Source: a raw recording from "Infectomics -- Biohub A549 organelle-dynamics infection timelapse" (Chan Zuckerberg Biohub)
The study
Live A549 human lung adenocarcinoma cells carrying fluorescent reporters are filmed on a combined label-free and light-sheet microscope, with or without virus, to record organelles over the course of infection. For this marker there are 16 Zika fields (well B3) and 4 uninfected fields (well A3).

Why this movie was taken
It is one field of the Zika set (MOI 5), not chosen for what it shows. Left: fluorescence, green = TOMM20 (mitochondria; inferred from the plate name and signal pattern, as the archive labels the well G3BP1), magenta = pAL17, a viral infection reporter. From general knowledge, not the record, such sensors are anchored in the endoplasmic reticulum and move into the nucleus once cut by the viral protease. Right: label-free phase of the same field, one plane. 67 frames, 30 min apart, from 3 h to 36 h after infection (start time taken from the archive's 'hours post perturbation'); virus was added before filming. 0.227 µm per pixel. Fluorescence is a projection that may not span the whole cell depth, shown at gamma 0.7 with fixed contrast; bright parts may saturate. Bleaching, drift and focus are uncorrected. Fields of a well may overlap.

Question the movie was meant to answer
Do the reporter's location, the mitochondria and the cells' shape or number change over this period, and if so when and in which cells?

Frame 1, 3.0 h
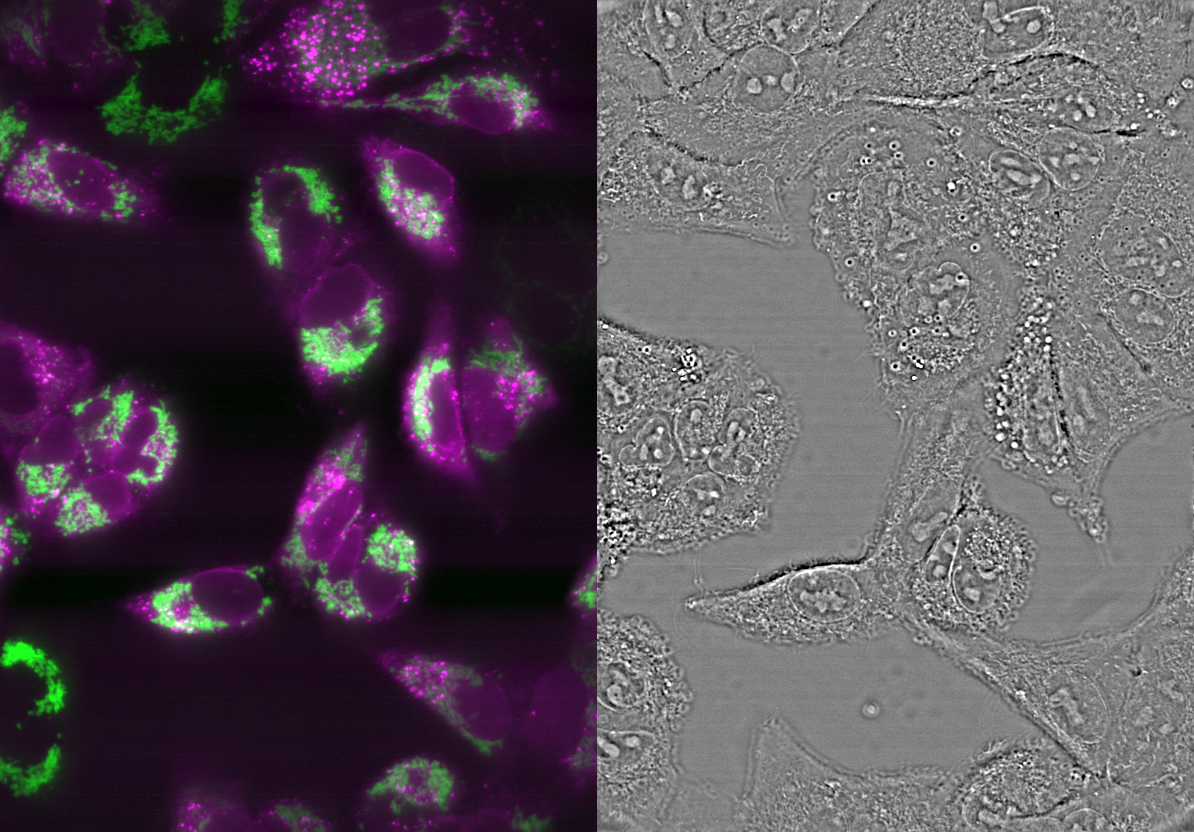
These A549 lung carcinoma cells have met Zika virus, but at 3 h they still look like ordinary adherent epithelial cells. They lie flat in patches with open substrate between them, and phase shows intact nuclei with prominent nucleoli and no obvious rounded, dying cells. Refractile droplets, probably lipid, crowd a few cells.

TOMM20, a mitochondrial outer-membrane import receptor, marks short tubules and grains packed beside the nucleus, often as a crescent on one or both sides. The pAL17 reporter outlines the nuclear envelope in several cells, as expected of an ER-anchored protein, since the envelope is continuous with the ER. It also fills the cytoplasm and forms puncta, perhaps aggregates or lysosomal material. The nuclear interior is only faintly labelled, with no strong accumulation.

Expression is uneven: some cells show mitochondria with little reporter, and others seen in phase have almost neither, so a dark nucleus need not mean an uninfected cell.

Zika genomes are known to be translated on the ER into a polyprotein that the viral NS2B-NS3 protease helps cut. If enough protease accumulates, the reporter should be released into the nucleus. The film tests when that happens, cell by cell, and whether mitochondrial rearrangement, rounding or loss follows.

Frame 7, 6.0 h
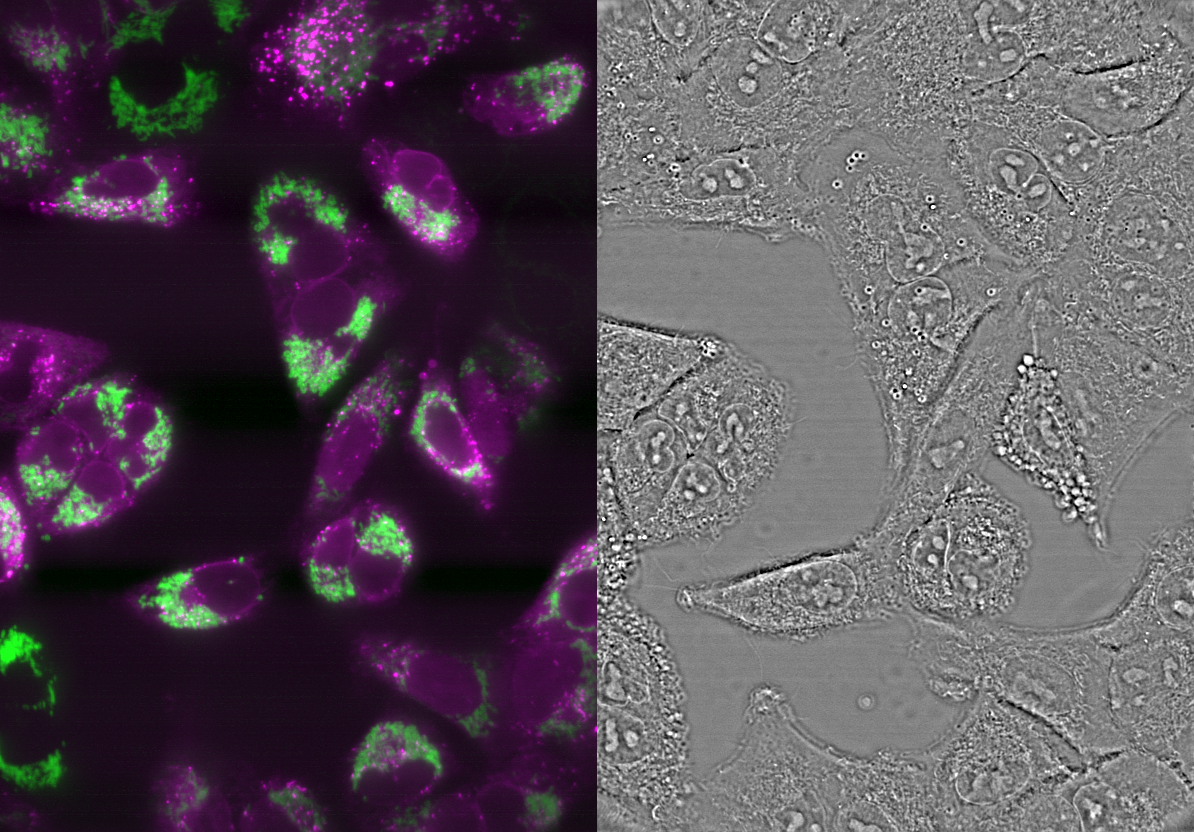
The cells are still in ordinary migratory behaviour, with no sign yet that viral protease has accumulated. pAL17 still outlines nuclear envelopes and marks cytoplasmic puncta, and no nucleus steadily brightens. Several nuclei, including that of the spindle-shaped cell near the centre, hold a diffuse haze about as strong as their cytoplasm. It is better treated as a baseline than as cleavage, and could include uncleaved or out-of-focus reporter.

That spindle cell slides away from its rounded neighbour toward the droplet-rich cell. TOMM20-marked mitochondria are repositioned as cells change shape: in the upper of two touching cells they shift from flanking the nucleus to capping its far side, and in the droplet-rich cell a one-sided crescent becomes a near-ring. Microtubule transport and nuclear movement probably drive this, so it need not be viral.

The droplet-rich cell also narrows and its droplets stand out more, possibly early stress, but it remains attached. No cell clearly dies or divides, consistent with infection still being early.

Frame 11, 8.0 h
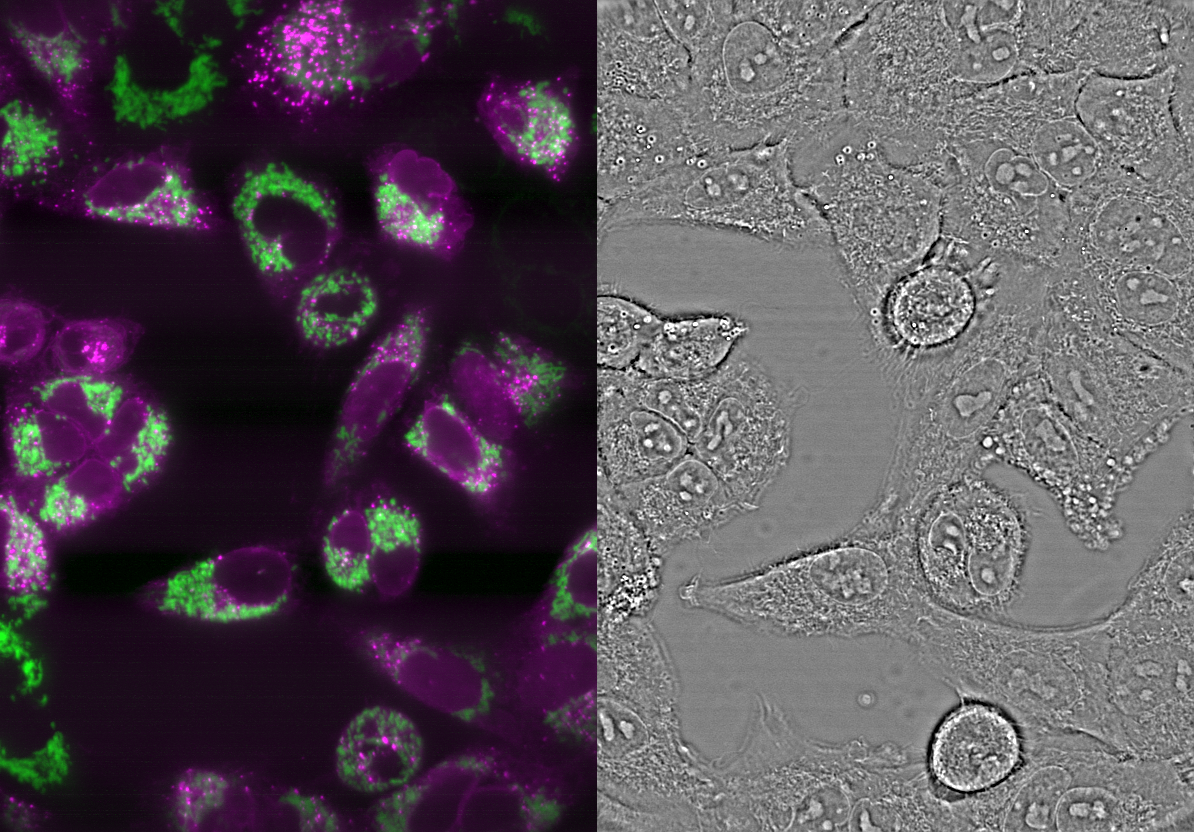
The culture is still cycling: one cell divides and two others round up, probably for mitosis. The pAL17-rich cell beside the four-cell cluster is a ball at 6.5 h, blebs at 7.0 h and is two attached daughters by 7.5 h. By 8.0 h, pAL17 again outlines nuclei in them.

The lower of the two touching cells rounds between 7.0 and 7.5 h. Its TOMM20-marked mitochondria leave their juxtanuclear mass, disperse and become granular around a clear central bar, perhaps where chromosomes exclude them. In other cells, mitotic CDK1 activates the fission protein DRP1, helping partition mitochondria between daughters. A cell near the lower edge rounds by 8.0 h with similar scattering. Early death remains possible until these two divide.

The droplet-rich cell respreads with a ruffled margin, so its earlier narrowing was reversible and weak evidence of stress. No interphase nucleus clearly gains pAL17 over baseline, so viral protease activity remains undetected.

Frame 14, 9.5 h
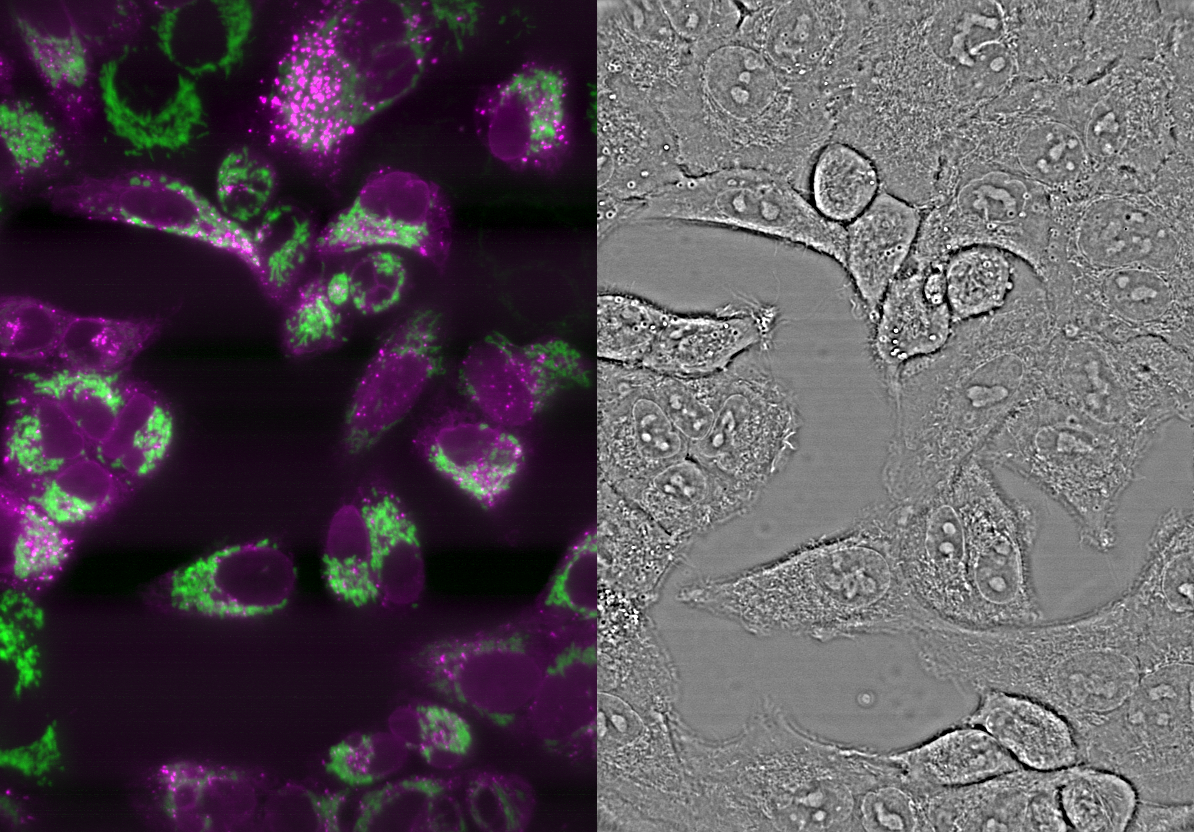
The rounded cells were mitotic: both complete division, removing the early-death reading left open before. The lower-edge cell blebs and elongates by 8.5 h and is two smooth daughters by 9.0 h. The lower of the two touching cells also splits by 8.5 h, but one daughter blebs vigorously until 9.0 h before smoothing. A small TOMM20-positive body remains between these daughters, probably a cytoplasmic lobe left by untidy cytokinesis. Cortical blebbing is common as actomyosin tension rebalances at mitotic exit, so by itself it is not apoptosis.

The upper touching cell follows: its mitochondria scatter as it rounds by 8.5 h, and by 9.5 h it is two neighbours, one still round and one respreading. Another cell is rounding near the lower edge, its fate unknown.

The droplet-rich cell is flatter with fewer conspicuous droplets, further weakening stress. pAL17 haze in the top-right cell's nucleus looks clearer, but mitochondria have moved off it; no interphase nucleus convincingly reports viral protease activity.

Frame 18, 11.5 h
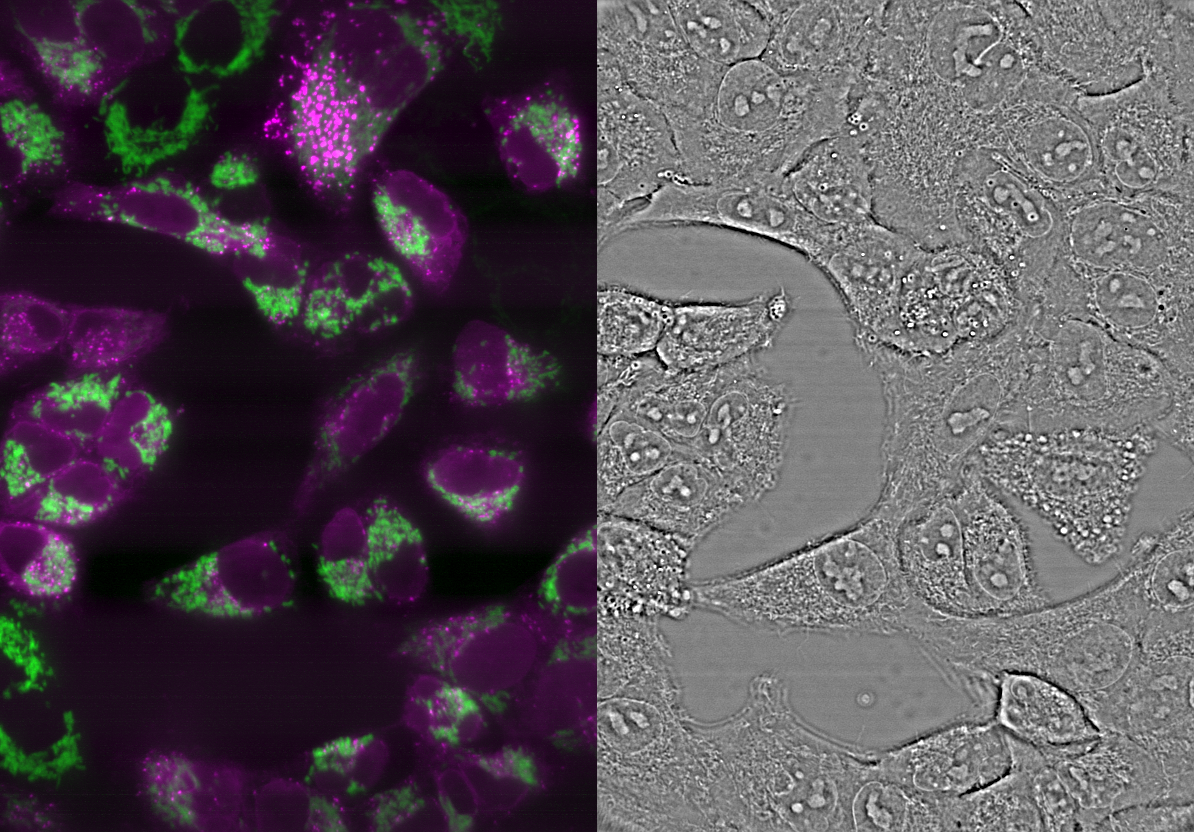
Mitotic exit is finishing: daughters of both touching cells flatten, and their TOMM20-marked mitochondria gather into juxtanuclear masses again. The blebbing daughter is slower. Its side lobe is a separate refractile body at 11.0 h but is no longer distinct at 11.5 h, when both mitochondrial masses lie within what looks like one flat, vesicle-filled outline. The lobe was probably reabsorbed; incomplete cytokinesis leaving a binucleate cell is possible, but overlapping daughters could look alike.

The droplet-rich cell, now triangular at the free edge on the right, becomes vesicle-rich again. It is smooth at 10.5 h and covered to its margins by 11.0 h, while its mitochondria narrow to a crescent under the nucleus. So fast a switch suits surface blebs or swelling on retraction better than new lipid. The same cell carried such vesicles from 3 h and had largely lost them by 7 h, which weakens a viral cause.

One nucleus now leaves baseline: in the right-hand cell of the cluster, nuclear pAL17 climbs from about 0.7 of the cytoplasmic level at 9.5 h to about 1.2 at 11.5 h. Early protease cleavage is possible, but shifting mitochondria and cell thickness could do the same.

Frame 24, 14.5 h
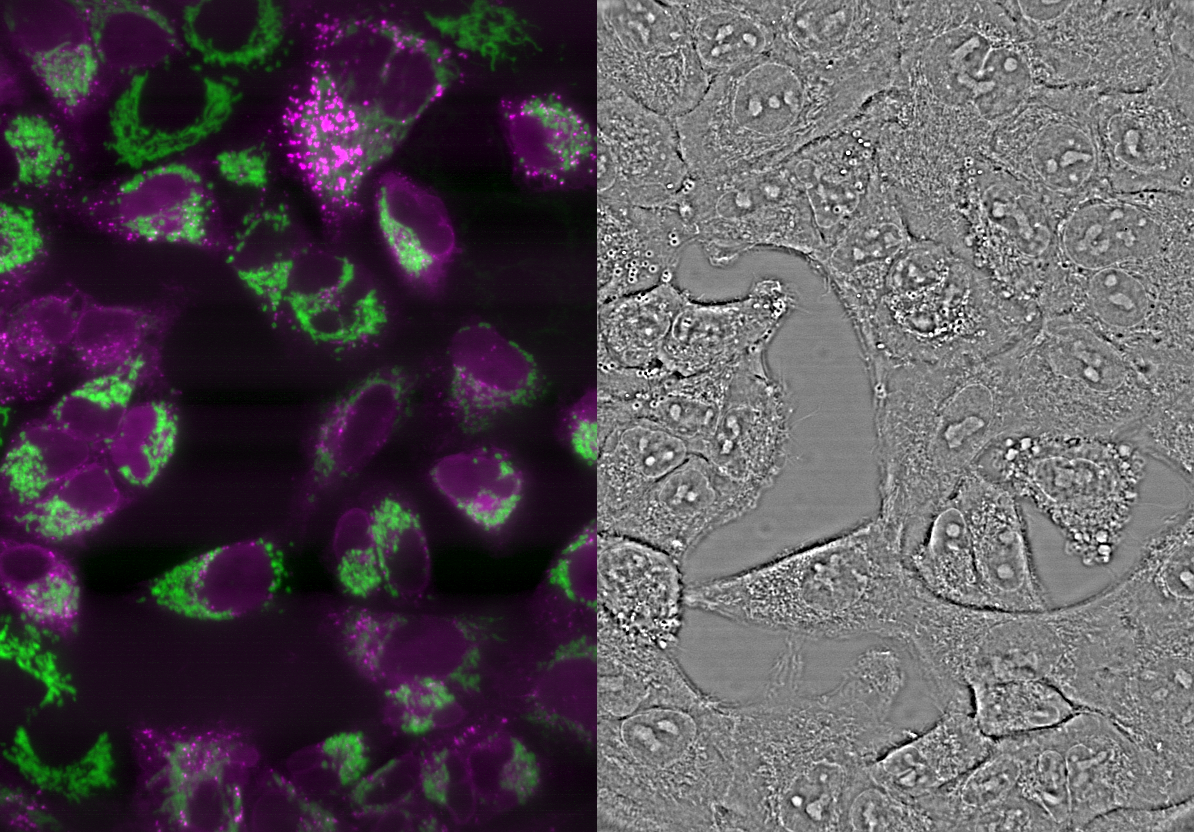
Viral protease has probably begun to act in a few cells. In the cluster's right-hand cell, in the elongated cell at the upper margin and in the top-right cell, nuclear pAL17 rises from roughly 0.4-0.7 of the cytoplasmic level at 9.5 h to about 0.9-1.4 by 14.5 h, and the nuclei themselves brighten. Changing thickness and mitochondrial position could add to this, but three cells rise together while the triangular cell stays near 0.6 and the spindle cell's nucleus dims.

The sheet is mainly spreading, probably by ordinary epithelial migration: its upper margin advances along the gap, and thin ruffling lamellae fill much of the lower gap after 13.0 h. The elongated cell draws in its tail by about 13.5 h, and its TOMM20-marked mitochondria gather around the nucleus.

The triangular cell goes the other way. Its outline contracts and coarse refractile vesicles crowd its edge by 14.5 h. It remains attached and has recovered from such a state before, so death is not established.

In the vesicle-filled mitotic daughter, mitochondria now arc around two clear spaces. That keeps a binucleate state possible, although vesicles hide the nuclei.

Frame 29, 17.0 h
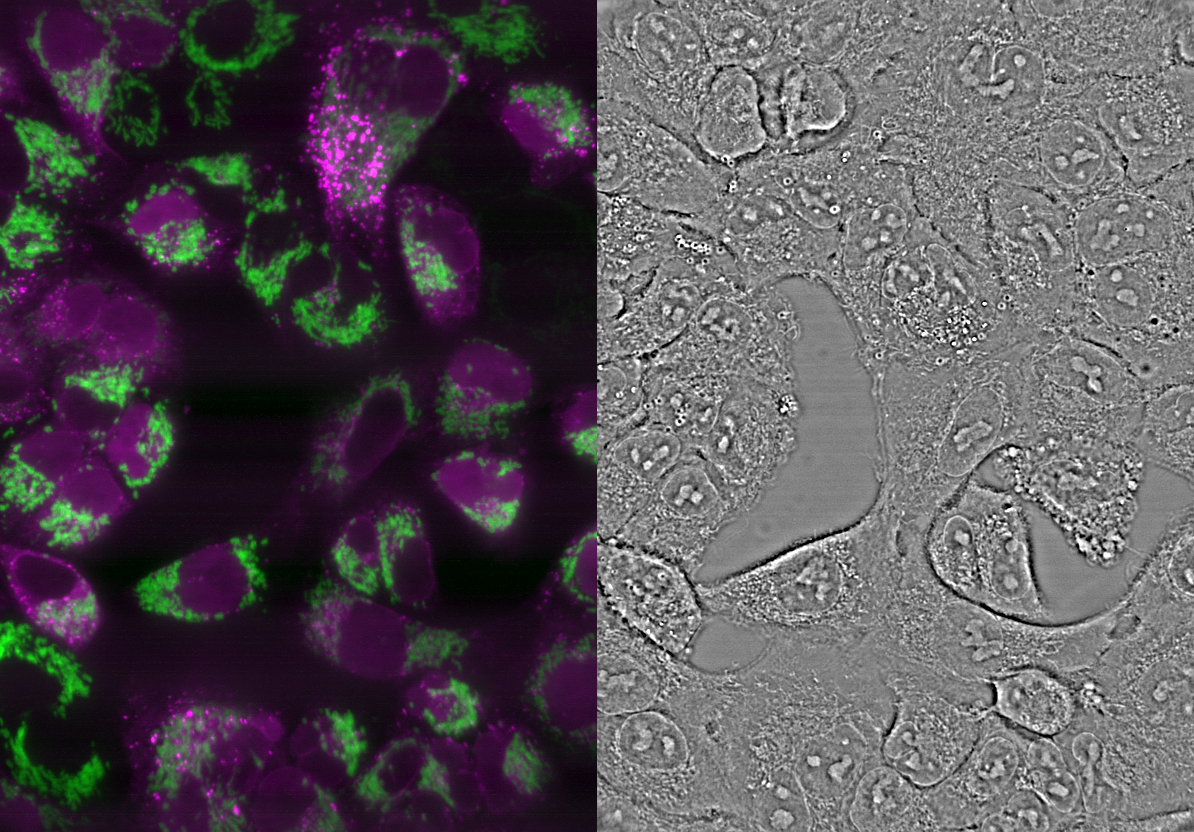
Protease cleavage is now the likelier cause of the nuclear pAL17. Nuclei of the cell above the gap near the left, the cluster's right-hand cell and the top-right cell reach about 1.5-1.8 times their cytoplasm by 17.0 h, and keep brightening while cytoplasmic reporter does not. The triangular cell lags, its nucleus just below cytoplasmic level, and the spindle cell and the lower-left cell keep darker nuclei inside reporter-bearing cytoplasm. Thickness and mitochondrial position may still contribute, but they would not be expected to raise several separate nuclei steadily.

The sheet keeps proliferating and closing its gaps, so infection has not visibly stopped the cell cycle or migration. The large upper-left cell with a perinuclear TOMM20 ring is flat at 16.0 h, round at 16.5 h and cleaving by 17.0 h, its mitochondria shared between both halves. Lamellae close most of the lower gap by 16.0 h and then slow, leaving a small hole; neighbours also seal the notch at the upper gap.

The triangular cell stays contracted and vesicle-rich without detaching. A small cell toward the lower right also compacts, with vesicles at its side; mitosis or stress could follow. The vesicle-filled daughter seems to contain two nuclei, strengthening the binucleate reading.

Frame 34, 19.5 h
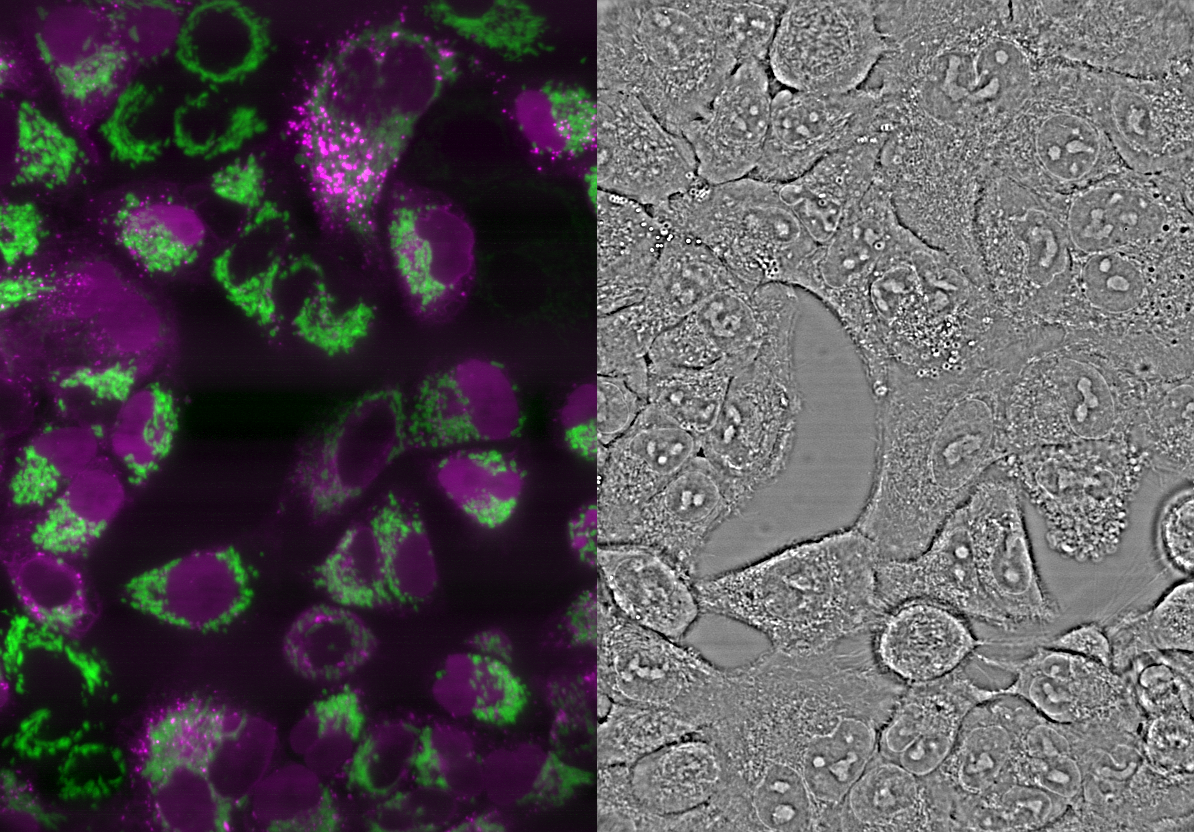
More cells now import pAL17, as expected if cleavage is spreading through the reporter-bearing cells. The triangular cell's nucleus passes its cytoplasm at about 17.5 h and reaches 1.4 times that level by 19.5 h. The cell above it, the top-right cell, the cluster and the cell above the gap, which rose earlier, reach about 1.7-2.0. The rise is gradual, over hours, and the cytoplasm fades as nuclei brighten. The spindle and lower-left cells keep darker nuclei inside reporter-bearing cytoplasm, so protease may be scarcer there.

Infection has not stopped mitosis. The cell beneath the spindle cell's two-nucleus neighbour has a filled nucleus until 18.5 h, then rounds by 19.5 h and loses that compartment, as expected if its envelope breaks down and nuclear reporter mixes with cytoplasm. A lower-left cell is round at 18.5 h, blebs at 19.0 h and appears divided by 19.5 h; others round at the right and upper margins.

The small compacted cell respreads, while the triangular cell stays vesicle-rich and attached. No death is evident.

